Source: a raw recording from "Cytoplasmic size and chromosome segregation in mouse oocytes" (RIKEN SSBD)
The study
The authors artificially halve or double the cytoplasm of mouse oocytes, film controls alongside, and examine the acentrosomal spindle, the chromosomes and entry into anaphase in meiosis I.

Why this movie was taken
It is one of many raw recordings made to compare oocytes of different cytoplasmic size. Whether this oocyte is halved, doubled or control was not recorded, nor was its stage at the first frame. Left panel: confocal fluorescence, a maximum projection of 11 planes 4 µm apart, so depth is lost. Markers are not named: green (EGFP channel) is probably spindle microtubules and magenta (mCherry channel) probably chromosomes, both inferred. Right panel: transmitted light, middle plane only. Scale 0.119 µm per pixel, field 53 µm. 200 frames, about 5.02 min apart, 0 to 1000 min; 13 are missing and black. Whole-field jumps are probably the microscope re-centring; whether the same cell stays in view throughout is not stated. Images are smoothed, gamma 0.8, with fixed contrast per channel; a weak channel may show mostly background. Bleaching is uncorrected. The recording was not selected for its content and may be uneventful.

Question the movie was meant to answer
How do the spindle and chromosomes behave over time in meiosis I, for comparison between oocytes of different cytoplasmic size?

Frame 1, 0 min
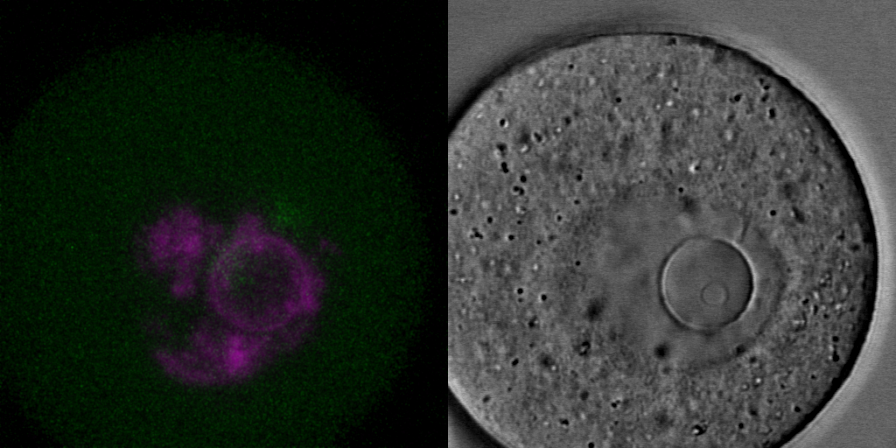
This is a mouse oocyte whose chromosomes have yet to be built into a spindle. Its cytoplasm holds the tubulin, regulatory proteins and organelles for meiosis I, while its nucleus, the germinal vesicle, holds the recombined homologous chromosomes at prophase arrest. In mouse oocytes generally, rising CDK1 activity breaks down the nuclear envelope. Without centrosomes, many acentriolar microtubule-organising centres (MTOCs) and chromosome-driven nucleation then build a spindle that becomes bipolar over hours, aligns the bivalents and moves to the cortex. When the spindle checkpoint is satisfied, APC/C triggers anaphase and polar body extrusion. Changing cytoplasmic volume tests whether it alters spindle size and shape, alignment, and checkpoint strictness, since kinetochore signals are diluted in a larger cell.

The oocyte still appears to be at the germinal vesicle stage: a granule-free nucleus encloses a sharp, roughly 11 µm nucleolus with a small internal cavity. The inferred chromatin marker rims the nucleolus, typical of transcriptionally quiet, fully grown oocytes, with other condensed clumps elsewhere in the nucleus. The probable microtubule marker is diffuse, as expected of unpolymerised tubulin, except for one faint focus by the nucleus, possibly an MTOC. No spindle exists. The cell's roughly 55 µm diameter would suit a halved oocyte, but doesn't prove it.

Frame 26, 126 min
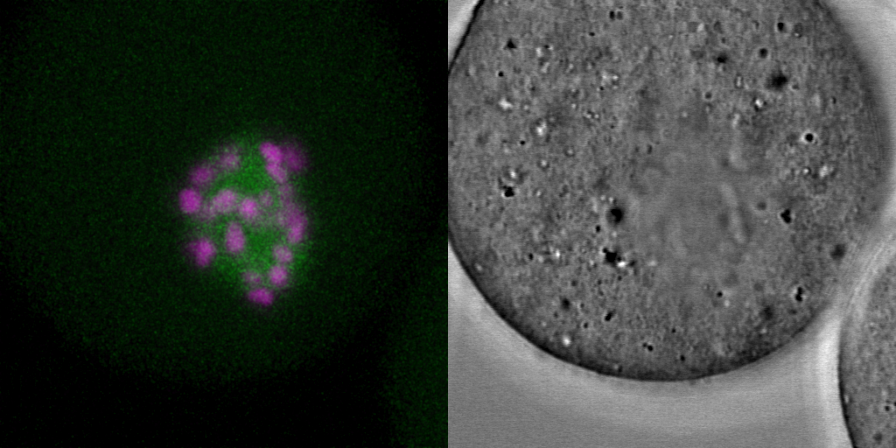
The oocyte has resumed meiosis and is building a spindle around its chromosomes. By 20 min the sharp nucleolus has gone and the clear nuclear area has lost its smooth outline, so germinal vesicle breakdown has probably begun or finished, as expected when CDK1 becomes active. The chromatin has condensed into three main clumps joined by thin threads, one still ring-shaped, probably where it had wrapped the nucleolus.

By 40 min the threads have shortened into compact chromosomes, and faint microtubule signal appears among them. By 85 min the clumps have resolved into many separate bodies, probably bivalents, around a growing microtubule mass, which is clearer at 106 and 126 min. Chromosome-driven nucleation, through RanGTP in other work, and MTOCs probably both feed it. Many bivalents lie around the edge of this roughly 15 by 19 µm mass, which fits microtubules pushing chromosome arms outward in early prometaphase. Without two focused poles or an aligned plate, the spindle is not yet clearly bipolar.

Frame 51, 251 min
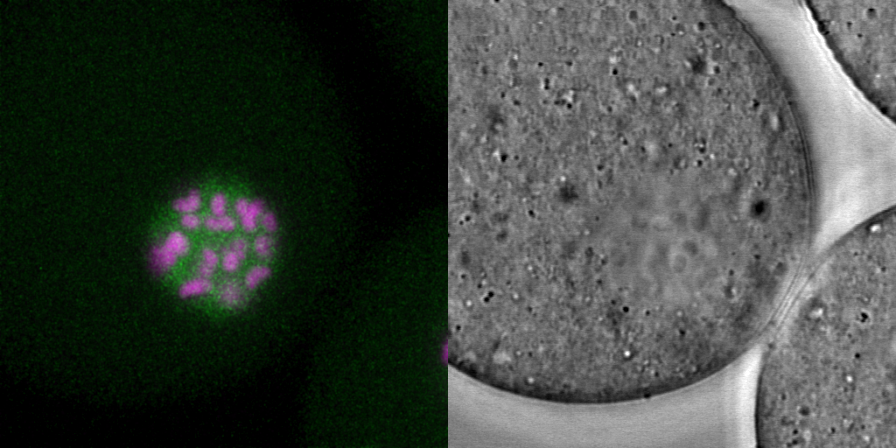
The spindle has become bipolar and the bivalents are congressing toward its equator. At 146 min microtubules begin to extend beyond the chromosome mass on opposite sides. By 166 min a spindle about 20 µm long carries the bivalents in a broad band across its middle, still too loose for a metaphase plate. In mouse oocytes, kinesin-5 and MTOC sorting drive this pole separation. At 191 min one chromosome sits at the spindle's flank, so alignment remains unsettled.

From 211 min the spindle appears shorter and rounder, until at 251 min the bivalents dot a disc about 15 µm wide. This is probably a bipolar spindle turned nearly end-on, or a rolling oocyte, more than collapse or dispersal; the projection then hides both pole separation and alignment.

The spindle's projected distance from the oocyte's centre rises from about 3 µm at 166 min to 10–11 µm by 251 min, possibly early actin-driven migration. It was already 6–7 µm off centre near 126 min, however, so rolling of the whole oocyte could account for much of this. No anaphase has occurred.

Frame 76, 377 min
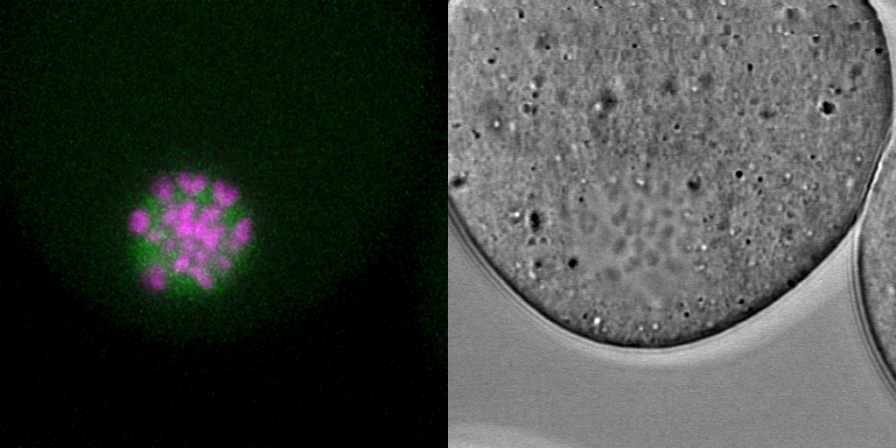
The oocyte remains in meiosis I, holding its bivalents on a bipolar spindle with no visible anaphase or polar body. At 312 min the spindle tips far enough to show its side: the bivalents form a band about 14 µm long, several of them stretched in parallel, with microtubules on both flanks. This strengthens the earlier end-on reading, because the round shape before and after reflects orientation, not collapse. The stretched bivalents suggest pulling on homologous kinetochores, though attachment cannot be seen.

By 357 and 377 min the spindle is nearly end-on again, and roughly 20 bodies, about the expected bivalent number, spread across a 14–15 µm disc. Their distribution fits a prometaphase-to-metaphase plate, but chromosomes off the plate in depth would be hidden. The spindle fills a granule-free zone, so it probably excludes larger organelles.

The spindle lies roughly 11–13 µm off centre, little more than the 10–11 µm at 251 min. Any actin-driven migration over these two hours is therefore slow, and continued rolling could explain the small change.

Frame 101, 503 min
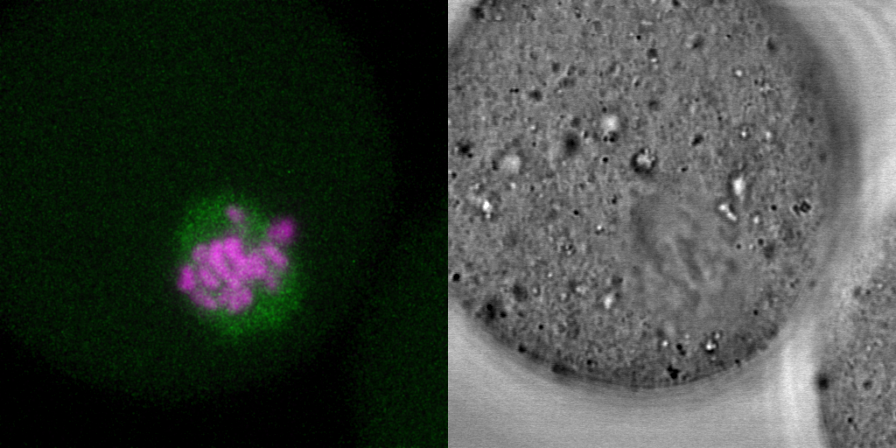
The oocyte has reached a metaphase-like state but is still holding in meiosis I, with most bivalents gathered into a plate and no sign of anaphase. Seen from the side at 417 min, the chromosomes form a compact band about 6 µm thick across a broad, blunt-ended spindle roughly 20 µm long. This supports the bipolar reading of the earlier end-on views. Blunt poles fit an acentrosomal spindle organised by many MTOCs.

Alignment is incomplete. At 417 min a small body lies toward one pole and a larger one sits at the plate's edge. The small body is not distinct at 442 min, but at 482 and 503 min a similar one again lies poleward; whether it is the same chromosome is uncertain. An incorrectly attached chromosome could help sustain checkpoint signalling. Meiosis I is reported to be unaffected by rare misaligned bivalents [PMC3898714], yet a single bivalent can delay anaphase in oocytes cut to half volume [PMC3220673].

After 442 min the spindle turns steeply, probably partly through whole-oocyte rolling. It remains about 13 µm off centre, so further migration is not evident.

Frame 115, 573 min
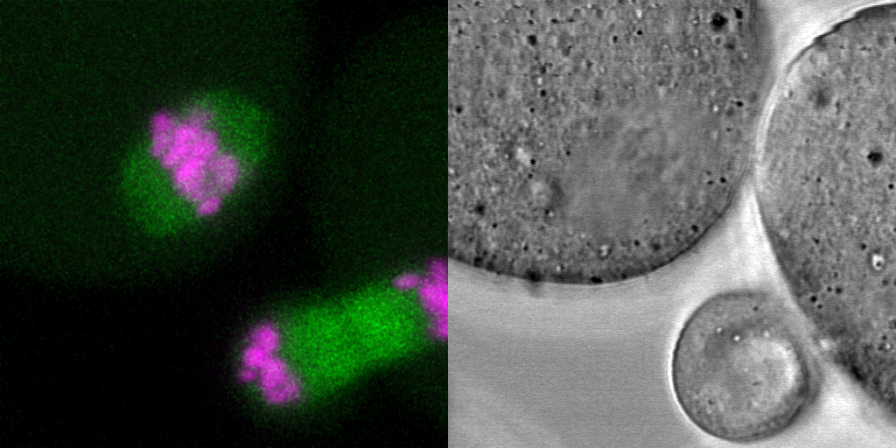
The followed oocyte is still in meiosis I metaphase, but its neighbour has already separated its chromosomes. Between 513 and 538 min the spindle turns nearly end-on and spreads its bivalents into a disc, then it tips to side view by 563 min. At that point one body still protrudes poleward. By 573 min the plate looks more compact, about 7 µm thick on a spindle roughly 21 µm long, with no body clearly detached toward a pole. Alignment has probably improved, although overlap in projection can mask a laggard. The spindle's axis runs roughly along the nearest cortex, whereas polar body extrusion usually needs one pole to lead.

A field shift brings in a late anaphase or telophase figure: two chromosome sets about 20 µm apart flank a dense microtubule midzone. One set lies in a round cell, about 16 µm wide in this plane, beside the neighbouring oocyte, probably its first polar body. APC/C has therefore acted there, showing that these oocytes are not synchronous. Different cytoplasmic volumes or start times could explain this.

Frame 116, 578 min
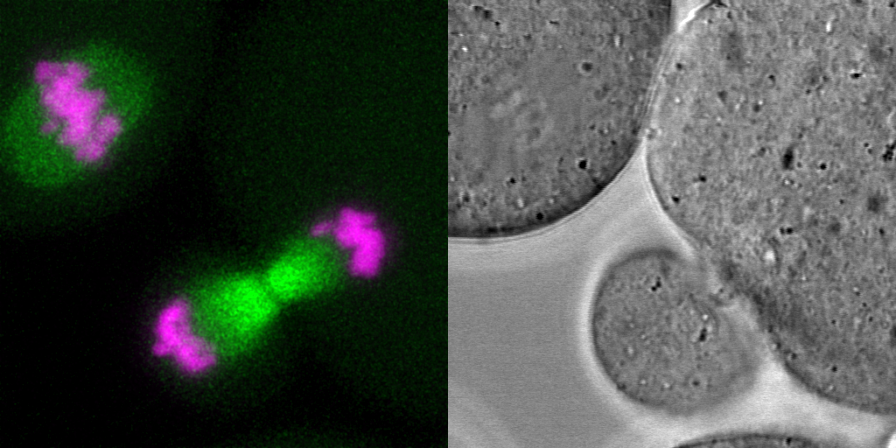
The neighbouring oocyte is now cutting off its first polar body. Within about 5 min its broad microtubule midzone has pinched to a waist about 4 µm wide, with brighter microtubule masses on either side. The waist coincides with the junction between the oocyte and the round cell, now about 20 µm wide in fuller section, which strongly supports the polar body reading. A contractile actomyosin ring is probably compressing the midzone towards a midbody, as in other oocytes. A small change in viewing angle may exaggerate the narrowing, but probably doesn't explain it.

The two chromosome sets lie about 24 µm apart, one near the polar body's outer cortex and the other inside the oocyte. Because the oocyte's set was cut off before, further spindle elongation can't be measured. A small chromatin piece still trails on the oocyte side, clear of the furrow, perhaps a late chromosome or stretched arm.

The followed oocyte keeps its plate, with one small chromatin body just off its face and no anaphase, so it has not responded to its neighbour's exit.

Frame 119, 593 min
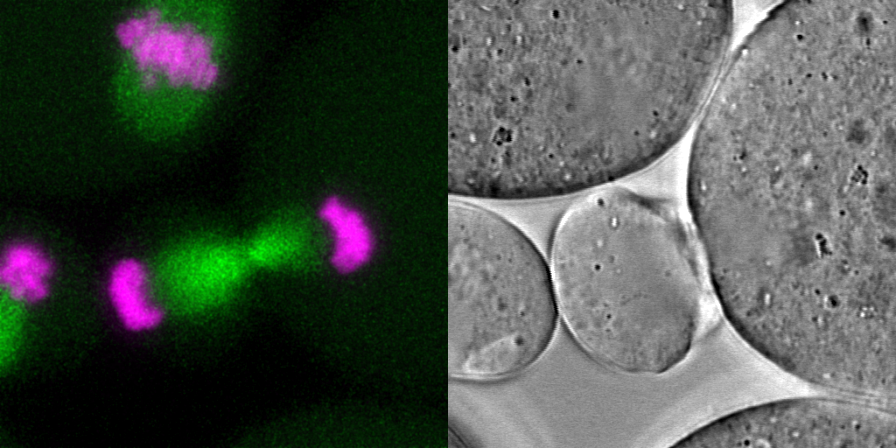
The neighbouring oocyte is finishing telophase I: its two chromosome sets reach a steady spacing as the furrow tightens around the midzone. The sets move from about 24 to 27 µm apart by 588 min and then hold, so anaphase B-like elongation has probably ended, though a small tilt could contribute. The trailing chromatin on the oocyte side is still there at 583 min but has joined its set by 588, making a late-arriving chromosome or stretched arm more likely than a permanent laggard. Both sets then become smooth, curved bars.

The midzone's waist narrows further, while its microtubules dim and leave a clear gap before the chromosomes. Spindle disassembly as CDK1 activity falls is the likely cause, although bleaching or defocus may add to the dimming. The polar body remains linked across the narrow bridge, so abscission is not shown.

The followed oocyte's spindle turns, but its chromosomes remain in a plate without anaphase. A faint, small chromatin body lies just poleward of that plate at 583–593 min, so alignment may not be complete. Another small cell with chromatin and microtubules enters the field, possibly a second oocyte's polar body.

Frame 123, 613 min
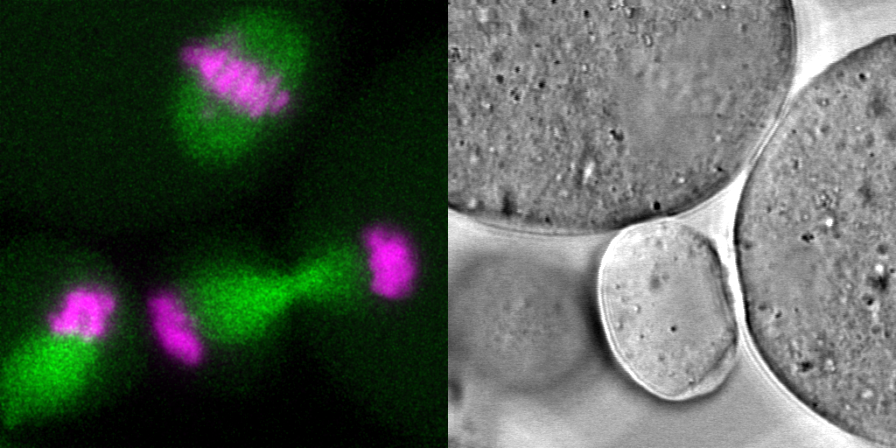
The neighbouring oocyte has settled into late telophase I, with chromosome movement nearly stopped and its polar body still tethered by microtubules. Its two chromosome sets hold at 26–27 µm apart, so elongation has paused or ended. The midzone is now two cones meeting at a thin waist, the likely midbody site. By 613 min the waist seems more drawn out, perhaps as the furrow compacts antiparallel bundles, but the sampled depth has also shifted. Continuous microtubule signal means abscission is still not shown. The polar body's chromosomes straighten from a curved bar and remain condensed, as expected for an oocyte passing directly towards meiosis II.

The other small cell's microtubules taper to a similar neck at 603 min. This strengthens its reading as a second oocyte's polar body, with a lobed chromosome mass against its midzone.

The followed oocyte still delays: at 613 min most of its bivalents form a tight, roughly 13–14 µm plate on a spindle about 20 µm long, with no separation. The faint small body seen from 583 min still lies about 5 µm off the plate toward one pole. One misaligned chromosome could therefore be prolonging checkpoint signalling; a single bivalent can do so in half-volume oocytes [PMC3220673]. Slower APC/C activation could also explain the delay.

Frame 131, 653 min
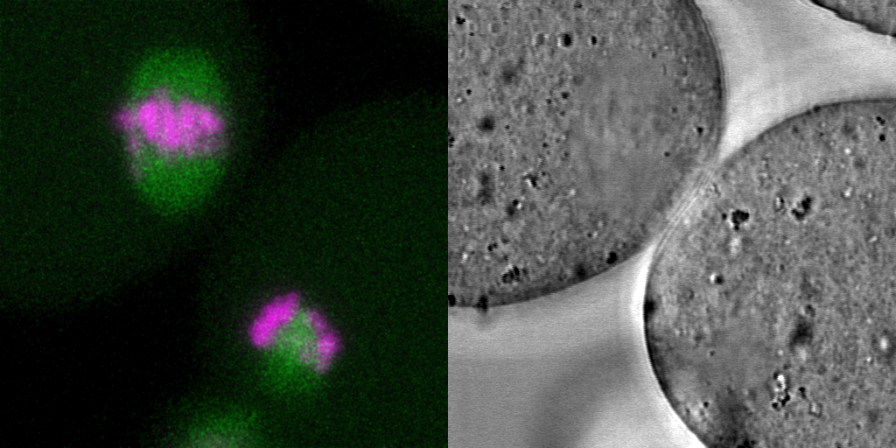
The neighbouring oocyte has probably begun turning from telophase I toward meiosis II. Its chromosome sets drift from about 27 to 29–30 µm apart by 633 min, while the midzone waist narrows almost to a point. Slow elongation or pulling on the bridge could explain this late gain, as could a small change in tilt. Over the same period the oocyte's set bends from a bar into a lobed arc, and by 648–653 min it arches over a short microtubule mass, with signal among the chromosomes. In other mouse oocytes, CDK1 reactivates without an interphase, so these microtubules may be starting the second spindle, although tilt could overlay the old midzone. The polar body's chromosomes also bend and roughen before leaving view. The bridge then becomes indistinct, so abscission remains unproven.

The followed oocyte still holds metaphase I. Around 633 min its bivalents look stretched in parallel, spanning about 10 µm along the spindle, but the band is more compact again by 648 min. This is not sustained anaphase; kinetochore tension, chromosome oscillation or a changing view could explain it. A small chromatin body lies 4–6 µm poleward in every view from 623 to 653 min, always toward the same pole. Its position and size match the faint body at 613 min, so it is probably one chromosome that fails to congress.

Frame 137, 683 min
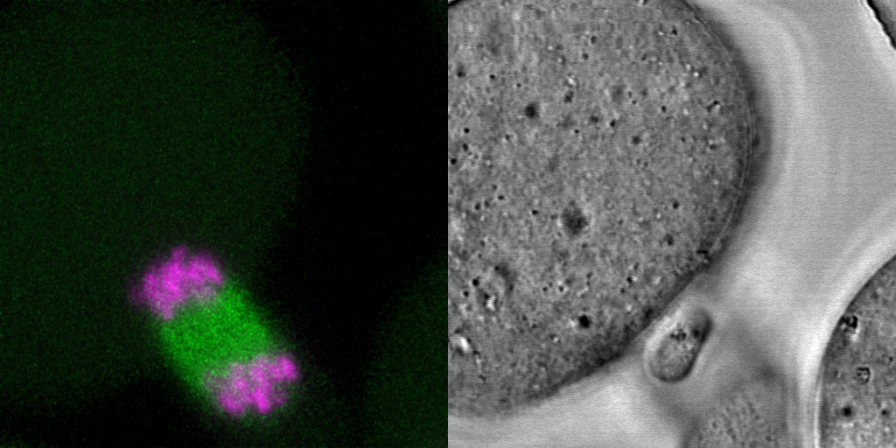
The followed oocyte has entered anaphase I, at least 100 min after its neighbour. Its bivalents still form one broad mass at 673 min, which could be tilt or the start of stretching. By 678 min they have split into two sets about 12 µm apart, then 15 µm by 683 min, so APC/C activation has probably let separase cleave arm cohesin. Microtubules concentrate into a dense midzone between the sets, as elongation replaces chromosome pulling.

The small poleward body is still there at 658–673 min and sits just outside the leading set at 678 min, so anaphase began without full alignment. Meiosis I is reported to be unaffected by rare misaligned bivalents [PMC3898714]. The body carries well under half the signal of a typical bivalent, so it may be a small bivalent, one homologue or a partly out-of-focus chromosome; aneuploidy could result. It is not distinct at 683 min.

The polar body is starting to form. At 678 min two lens-shaped bulges, about 12 and 16 µm long, overlie the cortex beside the leading set, and by 683 min the spindle pushes beyond the oocyte's outline, which is indented on both flanks. The midzone itself is not yet pinched.

In the neighbour, chromosomes surround a rounded microtubule mass at 658–663 min, strengthening the meiosis II spindle reading before it leaves view.

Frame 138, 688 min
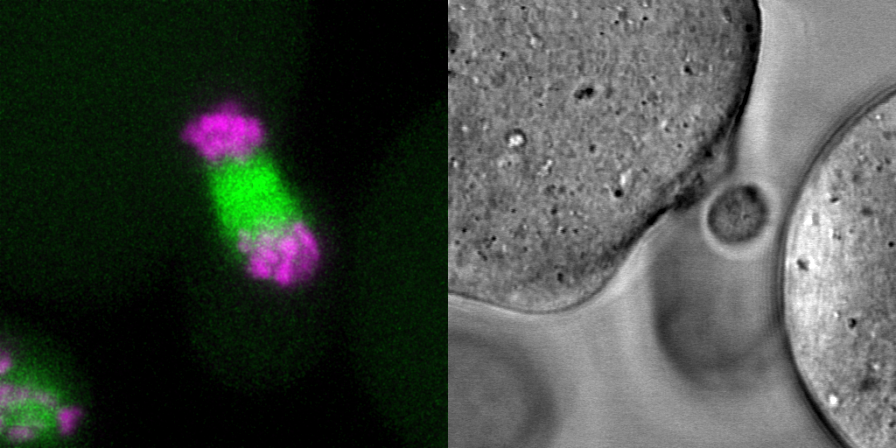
The followed oocyte is moving from rapid chromosome separation into late anaphase I, with its spindle becoming a denser midzone and its polar body taking shape. The two sets are only 15–16 µm apart, against 15 µm at 683 min. This is a smaller gain than the previous 3 µm, so separation may be slowing, although tilt could hide some elongation. Each set draws together: the inner one becomes a smoother, flatter bar, while the outer one keeps visible lobes. No lagging chromatin is evident in the midzone, and the earlier poleward body remains indistinct.

The midzone narrows slightly and its microtubule signal brightens, probably as PRC1-type crosslinkers bundle antiparallel microtubules, though orientation may contribute. It still lacks a furrow waist.

The outer set now lies inside a rounded lobe about 17 µm wide, out of focus in the mid-plane, whose cytoplasmic signal surrounds the spindle's outer half. This lobe is very probably the forming polar body, so the spindle is extruding one chromosome set across the cortex rather than merely rolling into view. A separate granular body about 7 µm across beside it is probably a cytoplasmic fragment.

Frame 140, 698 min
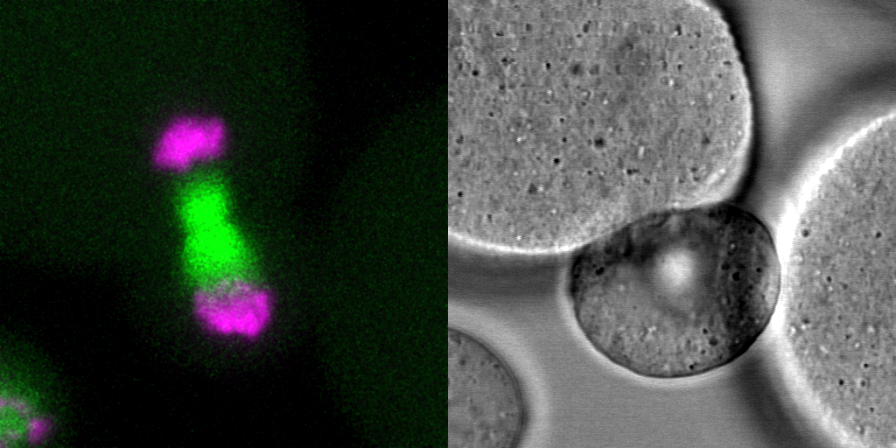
The followed oocyte is dividing its cytoplasm, with a furrow beginning to squeeze the midzone as its homologous chromosomes finish separating. The sets move from about 15–16 to 20 µm apart by 693 min, then barely further by 698 min. The slowing suggested at 688 min was therefore premature, or tilt had shortened that view. Sliding of antiparallel microtubules probably drives this late elongation.

The midzone shows a faint waist at 693 min and a clear one, about 5–6 µm wide, at 698 min, at the junction between the oocyte and the rounded body now in focus. The outer chromosomes lie within that body, so it is very probably the first polar body, with a contractile actomyosin ring closing its neck. It measures about 24 by 20 µm while pressed against neighbouring cells, only a little larger than the neighbour's polar body, which reached about 20 µm in its fullest sections.

Microtubules have cleared from beside the oocyte's set but still reach the outer one. No chromatin visibly trails in the midzone, and the wide bridge shows cytokinesis is incomplete.

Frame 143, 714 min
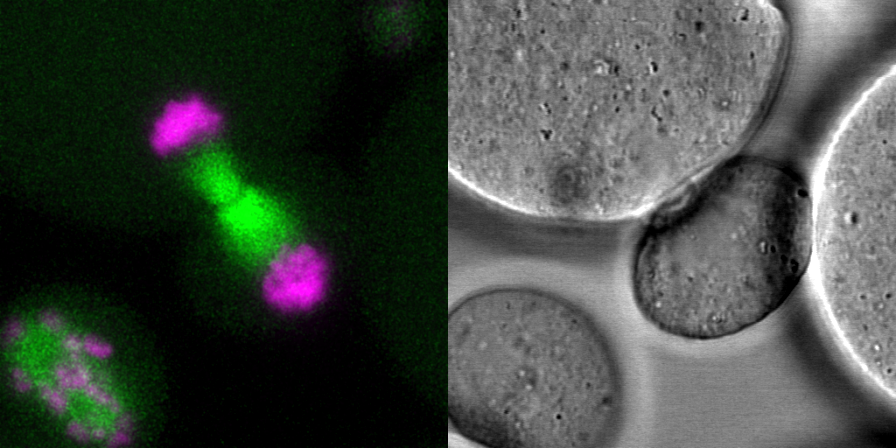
The followed oocyte is in telophase I: its furrow keeps tightening around the midzone while chromosome separation comes to a stop. The two sets move from about 20.5 to 22 µm apart by 704 min, then hold there, so antiparallel sliding has probably ended. The waist shrinks from about 6 to 3–4 µm, with most of this also done by 704 min, and leaves two microtubule cones. The broader, brighter cone lies on the polar body side. Both sets of chromosomes stay condensed; the polar body's draws into a rounder mass, while the oocyte's remains a bent bar. Microtubules still cross the neck, so abscission is not shown.

The spindle axis swings by about 20° together with the polar body, which flattens against the oocyte, suggesting that the tethered pair is rolling.

A nearby small cell, roughly 20 µm wide, shows separate chromosomes around an elongated, lobed microtubule mass. It may be a polar body assembling its own spindle, but its identity is uncertain.

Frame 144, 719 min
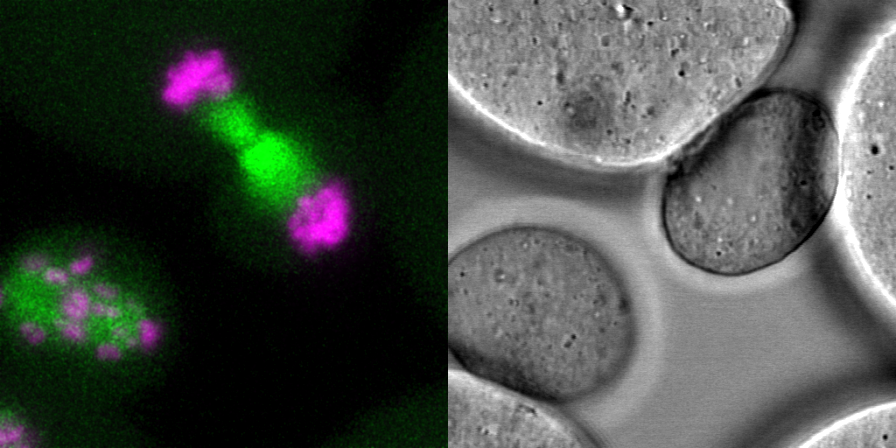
The followed oocyte remains in telophase I, and its chromosomes have stopped moving apart while its polar body stays tethered by microtubules. The two sets still lie about 22 µm apart and the midzone waist stays near 3–4 µm, so furrow closure has slowed or paused and abscission is not shown. The polar body's chromosomes look less like the rounded mass at 714 min and more like a lobed arc open toward the midzone, while the oocyte's set also looks lumpier. Both remain condensed without visible nuclear reformation, consistent with passing toward meiosis II, although slight rolling could change their outlines.

The nearby small cell now abuts a larger cell that contains chromatin close to the contact, which strengthens its reading as a polar body. Its separate chromosomes remain scattered around a microtubule mass rather than aligned, so it has probably assembled a disordered spindle-like structure. The change in that structure's orientation probably reflects rolling.

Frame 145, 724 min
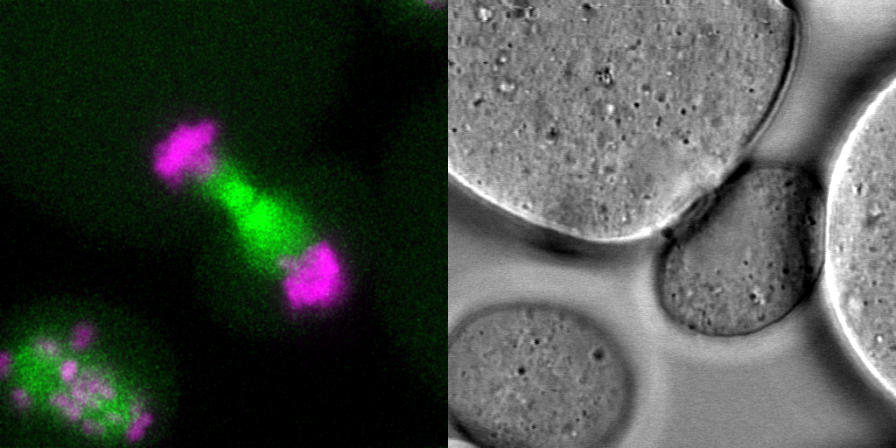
The followed oocyte stays in late telophase I, with its polar body still joined by a microtubule bridge and its chromosomes no longer separating. The two sets remain about 21–22 µm apart and the waist is still roughly 3–4 µm, so the furrow shows no measurable progress and abscission is not shown. The polar body's cone has lost its rounded, brightest bulge and now tapers more smoothly into the neck. The midzone may be starting to loosen or disassemble as CDK1 activity stays low, but a slight roll or change in depth could also explain this.

The polar body's chromosomes look compact again, with a small piece pointing toward the midzone, so the open arc at 719 min was probably a change of view. Both sets stay condensed.

The nearby small cell's chromosomes cluster more in the middle of its elongated microtubule mass, though some remain near its ends and flank. Its spindle-like structure may be gathering them, but there is no aligned plate, and rolling could produce the same change.

